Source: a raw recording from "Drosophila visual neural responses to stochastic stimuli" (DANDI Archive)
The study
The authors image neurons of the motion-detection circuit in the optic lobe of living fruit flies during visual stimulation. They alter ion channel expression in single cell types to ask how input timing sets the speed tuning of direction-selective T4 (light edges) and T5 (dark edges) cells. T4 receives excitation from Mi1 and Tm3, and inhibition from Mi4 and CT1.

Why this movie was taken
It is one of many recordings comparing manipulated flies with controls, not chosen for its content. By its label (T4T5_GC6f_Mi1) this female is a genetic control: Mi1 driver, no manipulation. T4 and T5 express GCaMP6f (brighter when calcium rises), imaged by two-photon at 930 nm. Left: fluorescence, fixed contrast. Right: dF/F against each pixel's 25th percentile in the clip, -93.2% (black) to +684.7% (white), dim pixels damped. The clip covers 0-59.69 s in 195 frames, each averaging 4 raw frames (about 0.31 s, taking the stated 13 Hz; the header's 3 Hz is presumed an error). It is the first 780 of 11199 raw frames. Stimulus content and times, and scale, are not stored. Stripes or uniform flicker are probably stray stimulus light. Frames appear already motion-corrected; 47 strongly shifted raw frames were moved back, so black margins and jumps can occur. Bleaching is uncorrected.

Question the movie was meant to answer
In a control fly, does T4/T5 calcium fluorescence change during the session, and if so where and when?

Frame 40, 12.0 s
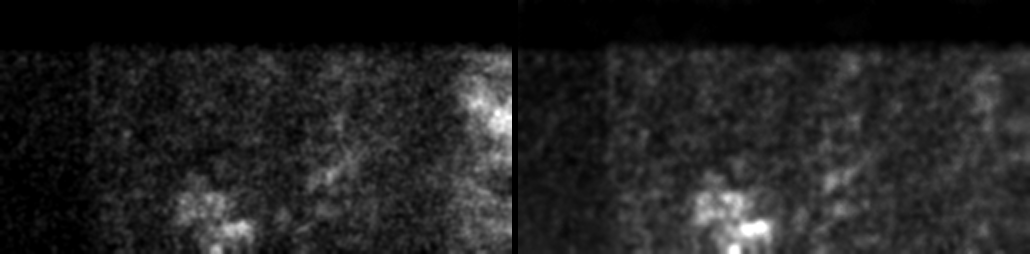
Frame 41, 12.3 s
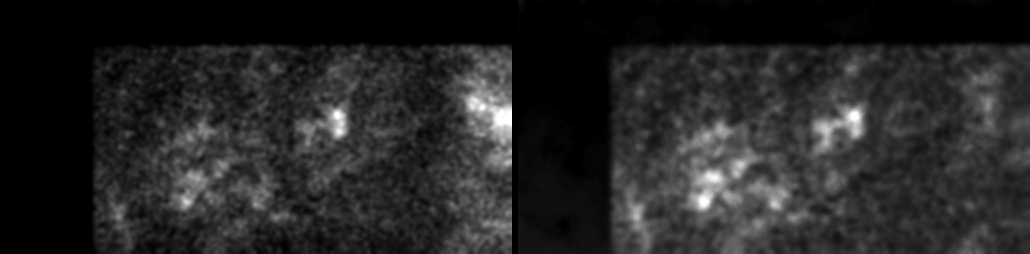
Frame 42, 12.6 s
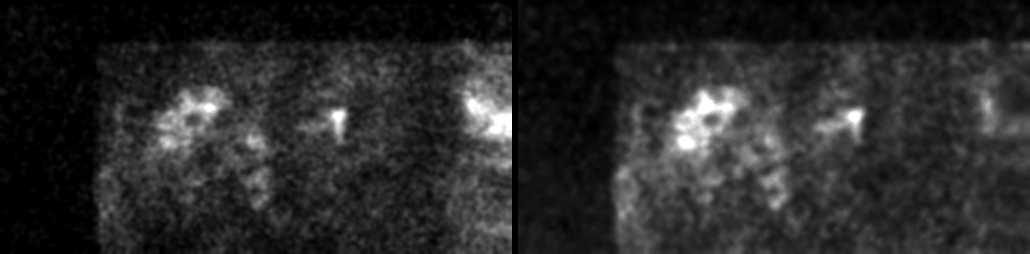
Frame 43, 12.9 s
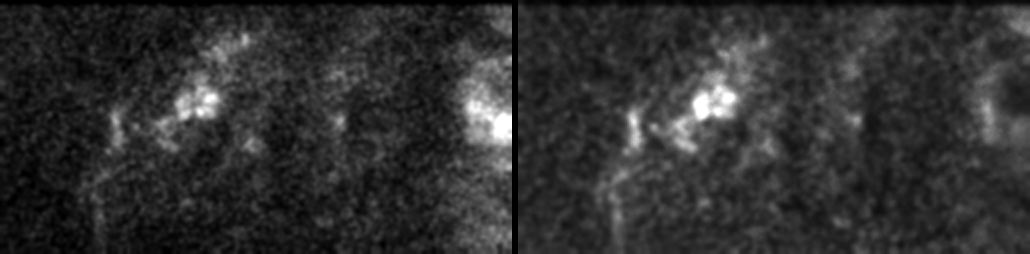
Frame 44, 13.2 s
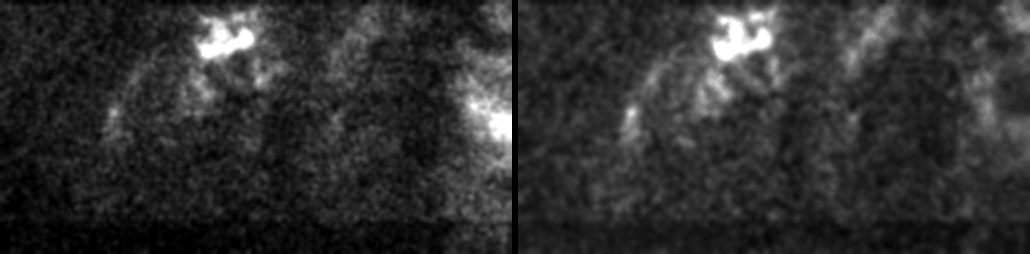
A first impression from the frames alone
The active front keeps one oblique tilt, so the layer that leads in one direction lags in the other. In sweep 1, at 12.0 to 12.3 s, activity in band 3 lies farther along the path than in band 1. In the reverse sweeps, at 33.8 s and 45.8 s, activity in band 4 lies behind that in band 2. Both place the active site nearer the dense tissue closer to the same end of the field. Fine processes on the other side (12.6 to 12.9 s, 33.2 to 33.8 s) continue the slant the opposite way. This suggests that terminals of one visual column lie on an oblique line crossing the layers. The 0.3 s lag in note 14 may then be anatomy rather than different response timing. Since this dataset asks about timing, fixed geometry could be mistaken for a delay. At 12.6 to 12.9 s bands 1 and 3 are nearly level, so the tilt is not uniform.

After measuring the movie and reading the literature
Activity front's tilt looks anatomical, not delayed
In all four waves of activity that cross this fly's motion-detector endings, the far layers lead when activity moves one way and trail when it moves the other, so the slanted front mostly reflects how the tissue lies in the image rather than slower responses in some layers.

What could not be tested comes first. Each wave strongly drives mainly one pair of bands, the waves have similar speeds, the stimulus is not stored, and the source paper could not be opened.

In this control fly, four waves of calcium activity cross the T4/T5 terminals in the first minute, two each way. In 4 of 4, activity nearer the dense tissue lies closer to the top of the field. The first reader proposed a fixed slant rather than different timing.

Direction is the test. A slow layer trails either way; a displaced layer leads one way and trails the other. Band 4 leads band 1 in 9 of 9 and 3 of 3 rows going up and trails in 17 of 17 and 8 of 8 going down. Five of six band pairs reverse; bands 1 and 2 are level. Spatial offsets cut the fit error from 0.61 to 0.33 frames; delays alone do not, and lags fitted together with offsets are near zero. An inserted one-frame delay was recovered as 1.03-1.13, so a comparable lag would have been seen. Narrow windows still permit lags around 0.2-0.3 frames.

Some results weaken this. Removing 20% of neighbouring light abolishes the reversal of band 3 against band 1 in sweep 3, and 30% removes band 4 from sweep 1; band 4 against band 1 survives 20%. Single-frame centroids look level at frames 42-43 and reversed at 44 and 112 for bands 1 and 3. Fibres continue the slant in three sweeps but not in sweep 2.

Processing is an unlikely source. Frame shifts move all bands together, sweep 2 has no black margins, and averaging four raw frames blurs timing but should not reverse its sign (inference). The dF/F baseline and fixed contrast act per pixel, not by direction.

Two of five other flies agree: in one the across-layer component reverses in 4 of 4 sweeps, in the other in one of two opposing pairs. Three were not testable. The angle differs between flies, as expected if the optical section matters (inference).

I conclude that fixed geometry most likely explains the tilt in this movie (about 0.85). Column slope, oblique section, screen tilt and receptive-field offsets between subtypes are not told apart. The biology is expected: T4/T5 axons keep retinotopic order, and the nearest paper corrects latency separately from position. I did not find this tilt in passages read. What remains is a caution: comparing layers at one image row in one direction would mistake about 0.2-0.4 s of geometry for delay.

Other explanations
1. Same delay in both directions: predicts same-sign lag; the sign flips and delay alone does not improve the fit (0.61 v 0.61). About 0.04 as main cause; a small added lag remains possible. 2. Subtype-specific delays of opposite sign (b3 early re b1, b4 late re b2), each pair read only in its preferred direction: would mimic the flip. Against it, b4 minus b1 flips in weakly driven directions up to 20% spill removal and band-free across-layer gradients flip; for it, b3 minus b1 in sweep 3 is not robust to spill. About 0.09. 3. Motion-correction shifts: common to all bands, and sweep 2 has no black margins yet shows the tilt. About 0.01. 4. Scan timing within frames and four-frame averaging: cannot reverse with direction (inference). About 0.01. 5. A stimulus edge tilted on the screen, seen in an oblique section: also geometry, not separable here.

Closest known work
Nearest: PMC8769539 (opened by passages): two-photon GCaMP6f in T4/T5 terminals in all four lobula plate layers, ON/OFF edges in eight directions; states T4/T5 are retinotopically organized, maps receptive-field centres and shifts traces by 9.6 degrees for latency. Same: place and latency treated separately. Differs: the passages report no tilt of the active front across layers or its reversal. Left as new: only the measured front tilt in this recording. PMC6797552 (opened by passages): EM of the second optic chiasm, T4/T5 axons keep retinotopic order; no activity. PMC5582866 (passages): layer preferred directions and direction selectivity about 0.8; no front geometry. PMC5047565 (passages): diagonal motion activates regions of two layers; no timing. PMC12488493 (passages): eye-to-T4 map; no terminal tilt in passages. PMC4496578 (passages): strata and axon paths only.

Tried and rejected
Delay-only model. Motion correction as cause. Level frames 42-43 as disproof: fitted timing at those rows keeps -0.6 to -0.9 frames, though single-frame centroids do not. Speed-based separation: speeds too similar. Sweep-2 fibre times: four points, inconsistent. Plane fits in three other movies: unusable. Uniform tilt across every band: rejected, b1 and b2 are level.

